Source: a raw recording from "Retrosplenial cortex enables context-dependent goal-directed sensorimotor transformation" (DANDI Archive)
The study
Thirsty head-fixed mice learn to lick for water within 1 s of a 3 ms deflection of one whisker, but only while one of two background noises plays (alternating every 20 trials). The authors ask how context changes cortical activity between sensation and movement.

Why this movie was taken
It is one of many task recordings, a calcium-insensitive control. Awake mouse PB197, left dorsal cortex through the cleared skull, widefield; single cells are not resolved. Marker tdTomato (line inferred): brightness reflects blood, movement or stray light, not calcium. One panel, dF/F minus each pixel's 25th percentile in the clip, -1.3% (black) to +4.7% (white); no haemodynamic, motion or bleaching correction. Anterior right, lateral up, midline along the bottom; the top right corner is outside the brain and can flicker. 200 frames, 0-29.85 s, each averaging 15 raw frames (0.15 s); pixels 27.8 µm, enlarged 2x. Events: 2.9 s whisker deflection, brown noise (unrewarded context); 10.4 s no-stimulus trial, pink noise (rewarded context); 19.2 s whisker deflection (noise not restated, presumably pink). No lick response in any; other movements unlisted. Approximate atlas positions (x, y %): whisker S1 (36,42), whisker M1/M2 (70,81), retrosplenial (43,90).

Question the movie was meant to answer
Without a calcium signal, does brightness change over time, where, and is any change related to the trial events?

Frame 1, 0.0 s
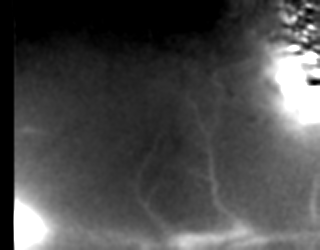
The left dorsal cortex is seen here through its blood supply rather than its spiking. tdTomato fills cells (line inferred) and does not sense calcium, so its brightness should stay steady unless something changes the light path. Haemoglobin in pial vessels and capillaries absorbs that light, so in other widefield work increased blood volume dims the tissue and reduced volume brightens it; brain movement shifts vessel edges. Normally a whisker deflection excites barrel cortex (whisker S1), then whisker motor cortex, and local arterioles dilate about a second later. This control asks how much of such a sequence could appear without a calcium signal, across two deflections and one no-stimulus trial.

No trial event has yet occurred. Central cortex, including whisker S1, lies about 0.3% below its own baseline, while the lateral margin is off the dark end of the scale. M1/M2 reads about 0.9% above baseline, but it lies where a vein reaches the midline, so that vein may contribute. Thin branching vessels, probably veins draining medially, and the midline, where the sagittal sinus runs, stand above baseline. The veins are simple bright lines without a paired dark edge, so they probably hold less absorbing blood or are differently focused, rather than shifted sideways. The saturated posterior-medial patch and the anterolateral glare bordering the flickering non-brain corner are probably stray light or movement. The non-neuronal signal is already uneven before any stimulus.

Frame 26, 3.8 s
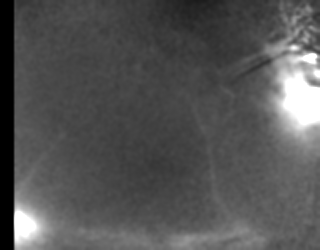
The cortex changes most before the whisker is touched, so this is background physiology and movement rather than a sensory response. Lateral cortex, well below baseline at first, rises by 1.2 s. Between 1.5 and 1.7 s most of the tissue dims by about 0.9%, the anterolateral glare then swells, and by 2.5 s both have largely reversed. Swings this fast and broad, of opposite sign, suggest a brain or body movement altering the light path. The paired light and dark streak beside the glare also fits a displaced edge.

The veins lose their bright contrast in the same step as the tissue, turn dark by 2.0 s, and the anterior one returns faintly at 3.8 s. They may have filled with blood, perhaps after a movement or a spontaneous change in arousal. They darken in place, without the paired edges of the streak, so sideways displacement is unlikely, but a focus change could do the same.

After the 2.9 s deflection, neither whisker S1 nor M1/M2 shows a discrete patch. The glare swells again at 3.1 s, but it had already done so at 1.8 s, so timing alone cannot tie it to touch.

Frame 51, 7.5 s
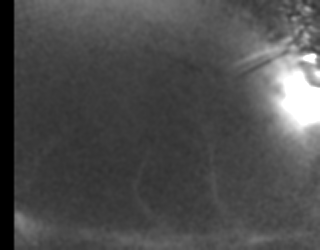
The cortex dims almost everywhere and then recovers, probably through a brain-wide rise and fall in absorbing blood with movement superimposed. The tissue steps down between 3.8 and 4.3 s, is darkest at 5.7-6.0 s, especially posteromedially, and rebounds by 6.9 s before easing slightly. The trough, nearly 3 s after the deflection, is late enough for vessel dilation. However, touch-evoked dilation would normally centre on whisker S1, and neither S1 nor M1/M2 stands out. An arousal-linked or spontaneous vascular swing fits better, and one deflection cannot exclude chance timing.

The veins' bright contrast disappears during the dip and returns at 6.9-7.5 s, the second vein by 7.2 s, in step with the tissue. They fade and return along the same course with no paired edges, so refilling and emptying fits better than sideways displacement; a slow focus drift remains possible. The saturated posteromedial patch collapses within about half a second, partly returns, then vanishes at 5.7 s. That speed favours movement or stray light, as does the lateral margin brightening at 4.1-4.2 s while the rest of the cortex dims.

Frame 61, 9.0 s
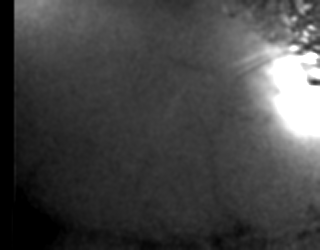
The cortex goes through another wide dip, this time with no trial event near it: the deflection was over 5 s earlier and the no-stimulus trial has not begun. The mouse probably moved or its arousal shifted on its own. Tissue starts dimming by 8.0 s, is darkest at 8.2 s as the anterolateral glare abruptly swells, then largely recovers by 9.0 s. Opposite changes within about a quarter second favour movement altering the light path. Whisker S1 and M1/M2 show no separate patch.

The vessels suggest a slower component. The two medial veins lose their bright contrast by 7.8 s, and the anterior one then turns dark along the same course, staying faintly dark at 9.0 s. The midline and posteromedial cortex also stay below their 7.5 s level. Lingering blood filling would explain this. A sideways shift would not, because the vein darkens in place without a bright edge beside it, but a focus change could. This unprompted dip weakens any link between the 5.7 s trough and touch.

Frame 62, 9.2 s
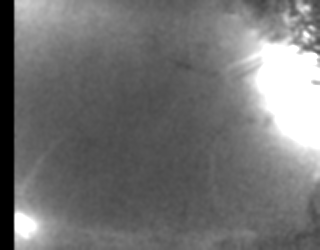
The mouse most likely moves again, changing the light path, because almost the whole cortex brightens within about 0.2 s. Vessels actively dilating or constricting need about a second, so they cannot easily explain so abrupt a rise. The posteromedial cortex jumps from the bottom of the scale to near saturation, the midline rises above its surroundings and the anterolateral glare spreads. The cortical margins rise more than the central tissue.

The vessels do not show a sideways shift. The anterior medial vein turns from faintly dark to faintly bright in place, without paired edges. The posterolateral vein brightens most and the posterior medial vein hardly changes, while a short lateral vessel segment grows darker. Blood passively squeezed from veins, refocusing or a change in illumination could each do this. In running mice the large draining veins also lose haemoglobin before the arteries gain it (PMC11931294), but that decline takes about a second.

Neither whisker S1 nor M1/M2 forms a separate patch. The no-stimulus trial is still over a second away, so this large change in a calcium-insensitive signal occurs without a listed trial event.

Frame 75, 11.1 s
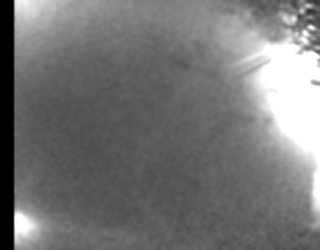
The light path through the brain keeps shifting without any touch, probably from continued small movements over slower blood-volume changes. After the 9.2 s jump the central cortex dims again, darkest at 9.8 s, while the lateral margin and midline stay bright. It is already lightening by 10.2 s, before the no-stimulus trial at 10.4 s, so the trial cannot have started that recovery. The anterolateral glare shrinks by 10.2 s and swells by 10.5 s, straddling the trial onset, but it has done this repeatedly without an event.

Both medial veins are clearest at 9.6 s and have lost most of their contrast by 9.9 s, just after the tissue dims. They then come back weakly, the anterior by 10.2 s and the posterior by 10.5 s, and fade again with the midline by 11.1 s. The veins therefore follow the tissue only loosely, and stay faint at 10.5-10.7 s, when central cortex is brighter than it was at 9.6 s. Larger veins and the capillary bed may change volume separately, or focus may drift.

Whisker S1 and M1/M2 form no separate patch after 10.4 s.

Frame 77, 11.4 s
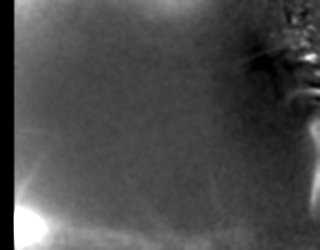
The mouse most likely moves again, because opposite ends of the cortex change in opposite directions within 0.3 s. The anterolateral glare shrinks by 11.3 s and has given way at 11.4 s to tissue at the bottom of the scale, while the posteromedial patch steadily enlarges, the midline brightens slightly and a bright spot appears at the lateral margin. Blood filling is too slow to explain this. In two other recordings from this mouse, frontal darkening with a bright posteromedial patch accompanies licking, so a jaw or body movement of that kind is a candidate; a tilt or a change in stray light could be how it acts.

Central cortex dims only modestly, and neither whisker S1 nor M1/M2 forms a separate patch. The frontal darkening comes about 1 s after the no-stimulus onset, with no touch and no lick response recorded. In a calcium recording it could pass for frontal suppression.

The medial veins stay faint throughout, with almost no change in contrast, so this movement leaves no clear venous trace yet.

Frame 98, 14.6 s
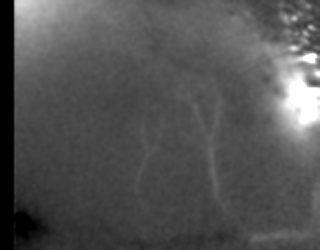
The mouse most likely makes a larger movement, holds it for about 1.5 s, then returns. Frontal cortex is at the bottom of the scale behind a fairly sharp oblique edge from 11.6 s through 13.1 s, and is restored by 13.5 s. In two other recordings from this mouse a similar frontal darkening with a bright posteromedial patch appears with licking, so a jaw or body movement is a better candidate than a raised forelimb, although no lick response was recorded here. The patch outlasts the dark frontal zone only briefly, recovers, then is black at 14.6 s as the glare saturates, so the two ends are only loosely opposed.

A plain shadow would dim vein and tissue alike, yet both medial veins turn dark at 12.0-12.8 s, darkest at 12.6 s, then brighten, anterior first. They change polarity in place, so blood filling and then emptying, or a focus change, must contribute, not a sideways shift. Central cortex reaches about 0.8% below baseline at 12.4 s, about a second after the movement begins, and is still dim at 13.5 s. That delay suits a vascular response to the movement.

Whisker S1 dims with its neighbours and M1/M2 lies near the shadow's edge. This swing follows no touch.

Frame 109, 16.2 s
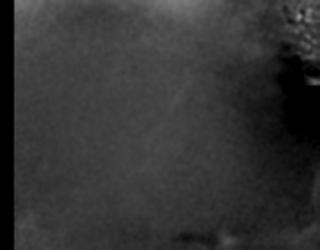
The mouse probably sits fairly still until about 15.3 s, then moves again while blood volume may rise across the cortex, nearly 6 s after the no-stimulus onset and 3 s before the next deflection. The anterolateral glare holds through 15.3 s, nearly collapses at 15.5 s, is bright again by 15.8-15.9 s and gives way to black frontal cortex at 16.2 s. Those reversals within 0.3 s are too fast for blood. The posteromedial patch blackens as the glare returns and recovers as it goes, suggesting tilt, although its recovery at 15.2-15.3 s under persisting glare shows the two are not strictly coupled.

The medial veins behave differently: clear at 14.8-15.2 s, they fade over the next second, the anterior one faster, to almost nothing by 16.2 s, largely regardless of which way the glare flips. Central cortex dims alongside them after 15.6 s. Slow blood filling fits this better than tilt alone, though gradual defocus remains possible. Whisker S1 dims with its neighbours, and M1/M2 lies in the broad frontal darkening.

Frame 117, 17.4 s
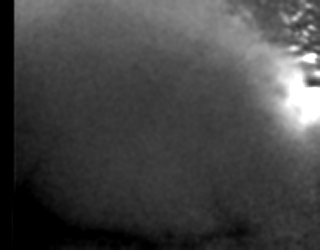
The mouse probably moves through at least two postures here, almost 2 s before the next whisker deflection, so no touch can explain the change. Frontal darkening spreads at 16.4-16.6 s, contracts to a small anterolateral spot by 17.0 s, then flips within about 0.3 s to a glare that saturates by 17.4 s while the lateral margin brightens. That flip is too fast for blood filling.

Posteromedial cortex turns black at 16.4 s while frontal cortex is also black, and both dark zones shrink together between 16.6 and 17.0 s. A simple see-saw tilt, as I favoured earlier, cannot account for this phase, so shadowing, focus or sideways shift probably contribute. The opposite pairing returns at 17.2 s.

A thin oblique bright line within the darkened tissue at 16.4-16.6 s lies where the paired light and dark streak stood beside the glare, so it is probably the same skull or vessel edge seen in new light, and it fades as the tissue recovers. The medial veins remain almost invisible, so the earlier possible blood filling or defocus has not visibly reversed. Central cortex, including whisker S1, changes little and forms no patch.

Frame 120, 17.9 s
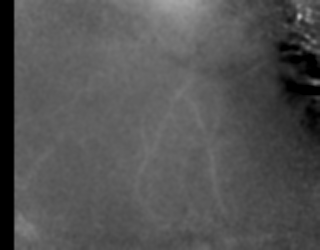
The mouse most likely moves again, and the cortex and its veins brighten together within half a second, over a second before the 19.2 s deflection. Central cortex rises steadily by about 1%, and the posteromedial black zone shrinks at 17.6 s, is almost gone by 17.7 s and is a faint bright patch by 17.9 s. The anterolateral glare still saturates at 17.6 s, breaks up at 17.7 s and gives way to black at 17.9 s. The posterior recovery therefore starts first, so the two ends are again only loosely coupled.

The medial veins begin to reappear at 17.6 s and are clearly bright by 17.9 s, along with finer posterior branches and a thin oblique frontal line. They brighten in place, without the paired edges a sideways shift would give. Blood leaving the veins and capillaries would brighten vein and tissue together, and movement could help by squeezing the veins; refocusing could sharpen so many vessels as quickly, though it would not by itself brighten the tissue.

Whisker S1 brightens with its neighbours, without a separate patch, and M1/M2 shows none.

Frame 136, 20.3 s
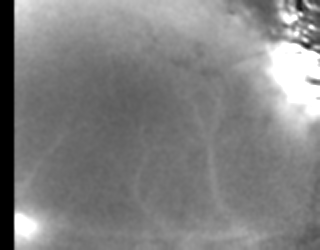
The mouse probably moves around the second touch, but this sequence begins before the 19.2 s deflection. Central cortex has been dimming since 18.3 s. The frontal darkening deepens to 18.6 s and is already shrinking by 19.1 s, while the medial veins are brightest at 18.3-18.5 s and mostly faded by 19.1 s.

In the 0.15 s that includes the touch, the posteromedial cortex drops and the veins all but vanish. By 19.5 s the frontal edge has flipped to glare and central cortex has dimmed further. This is too fast and broad for local arteriole dilation. A touch-triggered twitch may have contributed, but similar flips occurred without touch.

By 20.3 s both ends saturate together, the midline brightens and the veins return, much like the unprompted 9.2 s jump. Broad central cortex including whisker S1 brightens less than the margins, and its darkest point lies close to S1 about 1 s after touch, as local blood filling would predict. However, S1 was already about 0.1% dimmer than the smooth trend across its surroundings before the touch, the change since then centres about 1 mm anterior to it, and the margins also outpaced the centre at 9.2 s. A touch-evoked share is possible but not shown. M1/M2 shows no separate patch.

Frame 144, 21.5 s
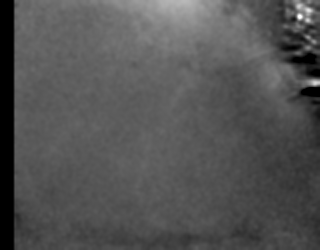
The mouse probably settles from its 20.3 s posture and then moves again, while the window in which touch-evoked vessel dilation would be expected, roughly 1-2 s after the deflection, passes without a growing barrel-cortex focus. The dim central zone that included whisker S1 does not deepen into a local patch: S1 stays within about 0.2% of one level, and its small deficit relative to its surroundings eases after 20.7 s. The lateral margin, after a brief further rise, and the midline fall instead, so by 21.5 s S1 blends with its neighbours and frontomedial cortex, around M1/M2, is slightly darker. This weakens the local blood-filling possibility I raised at 20.3 s, though a small response could be hidden.

The posteromedial patch has vanished by 20.7 s while the anterolateral glare expands; the glare then shrinks in steps and collapses between 21.3 and 21.5 s, too quickly for blood. The medial veins weaken by 20.9 s, recover slightly at 21.0 s, then fade, the anterior vein completely by 21.5 s and the posterior one only partly. Central cortex hardly dims meanwhile, so this is not a cortex-wide rise in blood volume; refilling confined to the veins, or a focus change, fits better.

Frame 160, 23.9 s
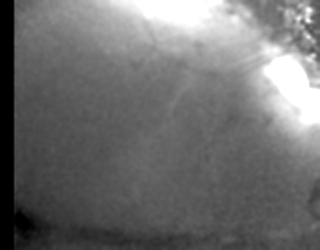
The mouse probably makes another large movement, superimposed on a slower vascular change. By 21.9 s almost the whole cortex has dimmed in an abrupt step, with anterior frontal and posteromedial tissue black and the anterior medial and posterolateral veins faintly dark. Within 0.3 s the posteromedial cortex flips to saturated while the frontal darkness persists, too fast for blood.

From 22.2 to 23.4 s central cortex brightens, with a brief setback at 23.0 s, and the medial veins emerge bright in place, a pace that fits falling blood volume, though slow refocusing could also sharpen the veins. By 23.9 s the ends have swapped: frontal cortex and the lateral margin saturate, the posteromedial patch is black, and the medial veins have largely faded, favouring tilt or a focus change for this last step.

The 21.9 s dip comes 2.7 s after touch, close to the delay of the 5.7 s trough after the first deflection. The courses differ, though: this one drops within about 0.3 s and starts to recover at once, whereas the first developed over more than a second. With the unprompted 8.2 s dip, coincidence is the simpler reading. Neither whisker S1 nor M1/M2 forms a separate patch.

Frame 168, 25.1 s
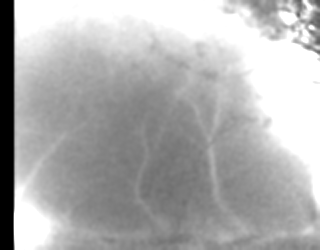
The mouse probably makes another large movement, 5 to 6 s after the last touch, and the vessels then settle more slowly. At 24.0 s posterolateral cortex blackens while the posteromedial patch starts to recover. By 24.3 s almost the whole cortex has brightened, with that patch and the midline strongest, a jump too fast for emptying vessels. Anterolateral tissue darkens to 24.6 s, then the lateral and frontal margins saturate by 25.1 s as the posteromedial patch shrinks and regrows.

The medial veins follow their own course: the anterior one emerges first and the posterior one is clear by 24.9 s, both persisting as the margins flip. Falling venous blood volume fits that pace. However, a thin dark vessel, perhaps an artery, crosses the bright anterior vein, so uniform blood loss cannot explain both. Arterial dilation alongside emptying veins is possible, as is a focus shift affecting vessels at different depths.

Whisker S1 lies in the broad, less brightened centre, and neither it nor M1/M2 forms a separate patch.

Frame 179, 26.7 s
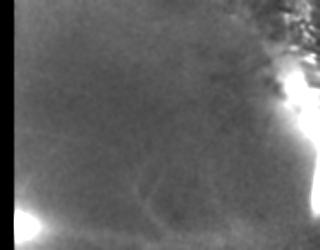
Blood volume probably rises across the cortex here, 6-7.5 s after the last touch, while the mouse settles from its earlier movement. The tissue holds its level to 25.7 s, dims, recovers briefly at 26.3 s, then dims most strongly between 26.4 and 26.7 s. It does not flip as it did before. That pace suits filling vessels, but the anterolateral glare retreats alongside it, so a slowly relaxing posture could contribute. The posteromedial patch also shrinks slightly, so the two ends now fall together instead of trading places as in a tilt.

The veins do not fade in unison. The posterolateral vein weakens first and the anterior one declines through 26.4 s, while the posterior one stays clear and gains a second tributary beside it from 25.6 s before fading at 26.7 s. Drainage territories refilling at different times could explain this, as could an uneven focus shift. The thin dark vessel outlasts much of the anterior vein's contrast, then is lost too.

Whisker S1 and M1/M2 dim with their neighbours, without separate patches.

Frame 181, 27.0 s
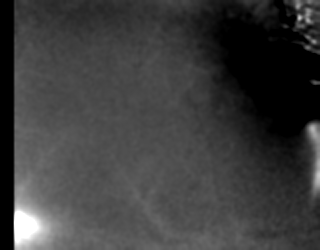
The mouse most likely starts another movement almost 8 s after the last touch, ending the settling phase. Anterolateral tissue turns dark beside the shrinking glare at 26.9 s, and by 27.0 s the darkness covers most of lateral frontal cortex behind an oblique edge, much as at 12.0 s. Blood cannot fill tissue that fast. The posteromedial patch stays saturated and shrinks slightly instead of growing, so a simple see-saw tilt fits poorly. A similar frontal darkening accompanies licking in other recordings from this mouse, so a jaw or body movement that shades or shifts the frontal edge is likely, although no lick is listed here.

Central cortex, including whisker S1, dims only slightly, and the midline loses some brightness. M1/M2 lies medial to the black zone and forms no separate patch. The posterior medial vein continues to fade but its trunk remains faintly visible, compatible with slow filling or defocus. The glare retreat and dimming just before 26.7 s may already have been the start of this movement, which weakens my blood-volume reading of that last step.

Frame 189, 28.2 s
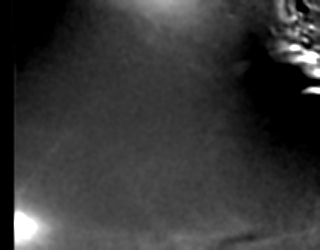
The mouse most likely eases out of the 27.0 s posture and then makes an abrupt movement, almost 9 s after the last touch. The frontal darkness deepens slightly to 27.4 s and shrinks by 27.8 s, as the posteromedial patch contracts. From 27.9 s frontal cortex is fully black again while the posteromedial patch and midline saturate, posterolateral cortex turns black at 28.1 s, and by 28.2 s the midline brightness has collapsed. This whole arrangement closely matches the one that accompanies licking in two other recordings from this mouse, and is absent from a trial there without a lick. The mouse therefore probably makes a similar jaw or body movement, although no lick response is listed and similar frontal darkening also occurs without one.

The anterior medial vein, faintly dark from 27.4 s, brightens along the same course at 27.9-28.1 s and is nearly gone at 28.2 s, as is most of the posterolateral vein's contrast. Veins brightening with the sinus and fading again so quickly suggest blood squeezed out and returning, or a brief change in illumination or focus, rather than sideways movement of those veins. The light-dark pair left along the anterior midline does suggest displacement there.

Central cortex, including whisker S1, dims gently to 27.3 s and hardly changes to 27.8 s, which could include slow blood filling. Neither S1 nor M1/M2 forms a separate patch.

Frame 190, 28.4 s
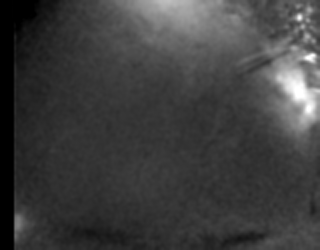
The mouse most likely swings out of the 28.1-28.2 s posture, because the cortical margins reverse within about 0.15 s, over 9 s after the last touch and far too fast for blood. Frontal cortex recovers from black to near the level of central tissue and the anterolateral glare returns, while the posteromedial patch collapses from saturated to a faint remnant. The ends trade places again, as in a tilt, but much of the black posterolateral cortex also recovers and the lateral margin's glow spreads forward, so more than one axis, or stray light, is still needed.

Paired light and dark streaks reappear beside the glare, much as at 1.8 s, fitting a displaced vessel or skull edge, or perhaps a hair in the light path. Along the midline, the anterior dark streak persists and a second appears posteriorly; displacement near the sagittal sinus explains this better than sudden filling.

Central cortex, including whisker S1, barely changes, and neither S1 nor M1/M2 forms a separate patch.

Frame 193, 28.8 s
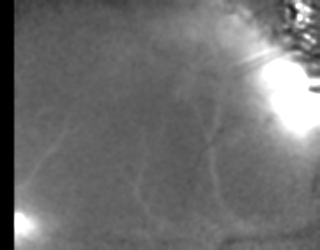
The mouse most likely moves again, into a posture or focus it has held before, over 9 s after the last touch. Within 0.15 s almost the whole cortex brightens, the anterolateral glare saturates and the posteromedial patch nearly does, as at 9.2 and 20.3 s, too fast for active vessel constriction. Central cortex then brightens more gradually to 28.8 s, which could include falling blood volume or simple settling. The lateral margin's glow meanwhile fades posteriorly.

The veins return faintly at 28.5 s and are clear by 28.7 s, and the thin dark vessel again crosses the anterior vein, much as at 24.9-25.1 s. The veins brighten in place, with no paired edges, so refocusing, or blood leaving the veins while an artery holds more, explains them better than sideways displacement; the speed favours refocusing or mechanical squeezing over ordinary dilation and drainage. The posterior midline streak disappears while the anterior one thins but persists, fitting displacement near the sinus.

Whisker S1 brightens with its neighbours, and neither it nor M1/M2 forms a separate patch.

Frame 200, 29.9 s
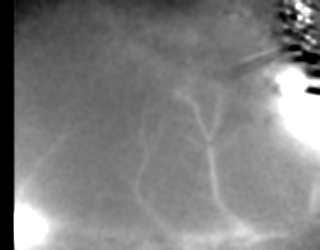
The mouse probably makes one more movement, and over the last half second the cortex brightens in a way that could include falling blood volume, more than 10 s after the last touch. The anterolateral glare swells to 29.4 s as posterolateral cortex blackens, then retreats quickly while that cortex recovers, pointing to tilt or stray light.

From 29.4 to 29.9 s central cortex rises by about 1%, and the medial veins and the midline brighten with it, the anterior vein reaching its strongest contrast of the clip. That vein gains side branches and joins a midline that was dark at 28.9 s, probably the sagittal sinus. Draining blood would brighten all of these, and they brighten in place, which argues against a sideways shift. The thin dark vessel fades simultaneously, so refocusing remains possible, although it would not by itself raise the tissue.

Neither whisker S1 nor M1/M2 forms a separate patch. Across the clip, brightness without a calcium signal changes strongly, mostly at the cortical margins and along vessels, with no consistent link to the three events, although so few trials cannot exclude a small evoked component.

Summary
TdTomato fills cells without sensing calcium, so this cortex reports what alters its light: haemoglobin in vessels, brain movement and stray light. The mouse probably moved repeatedly, because the cortical margins flipped within 0.15-0.3 s, too fast for active vessel dilation (9.2, 11.4, 17.2, 21.9-22.2, 28.1-28.5 s). Frontal and posteromedial cortex sometimes traded places, but over the whole clip they were not opposed, so a simple tilt is not enough. The frontal darkening (11.6-13.1, 27.0-28.2 s) resembles what accompanies licking in two other recordings from this mouse, almost exactly at 28.1 s, so jaw or body movement is a likely cause although no lick response is listed here.

The medial veins brightened and darkened in place, without the paired light and dark edges seen at the streak beside the glare. Sideways displacement therefore explains little of their change; blood content, focus or illumination must. Their contrast broadly followed central cortex, which fits blood volume: clear at 0.0 s, dark at 12.6 s, bright again at 17.9 s, strongest at 29.9 s. Whisker S1 changed almost exactly with the rest of central cortex. M1/M2 lies where a draining vein reaches the midline, so it cannot be read apart from that vein.

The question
Partly answered. Brightness clearly changes without a calcium signal: most at the anterolateral and posteromedial margins, which saturate or turn black, then along veins and midline, and by up to about 2% in central cortex. No consistent event link appears. Large changes came without a listed event (9.2, 12.0, 28.1 s), and the flip near the second touch belonged to a sequence already under way by 18.3-19.1 s. After the 2.9 s touch S1 showed no local change. About 1 s after the 19.2 s touch the darkest central point lay near S1, but that small deficit of about 0.1% preceded the touch. In a calcium recording from another mouse, the same comparison does show a barrel-cortex focus at touch. Two touches and one no-stimulus trial cannot exclude a small evoked component, and one uncorrected channel cannot fully separate blood from movement.

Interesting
1. Movement may drive the veins. After the 11.4 s movement, veins and tissue darkened for about a second and then the veins brightened for two; in another recording from this mouse the veins darkened and then brightened similarly after a lick. In running mice, large draining veins lose haemoglobin first and regain it later (PMC11931294), a different order, so the type of movement may matter. Moderate confidence that veins change with movement, low in cause; synchronise body video with haemoglobin-sensitive reflectance imaging.

2. The cortex dimmed broadly at 5.7 and 21.9 s, each about 2.7 s after touch, but the first developed over more than a second and the second in about 0.3 s, and the 8.2 s dip was unprompted. Probably coincidence; average many touch and no-stimulus trials with pupil tracking.

3. Vessels of different kinds sometimes moved apart: a thin dark vessel, perhaps an artery, crossed the bright anterior vein at 24.9-25.1 and 28.8 s. An artery filling while veins empty would do this, or focus may shift across depths. The separation is fairly certain, its cause is not; measure vessel diameters by two-photon microscopy and record focus shifts.

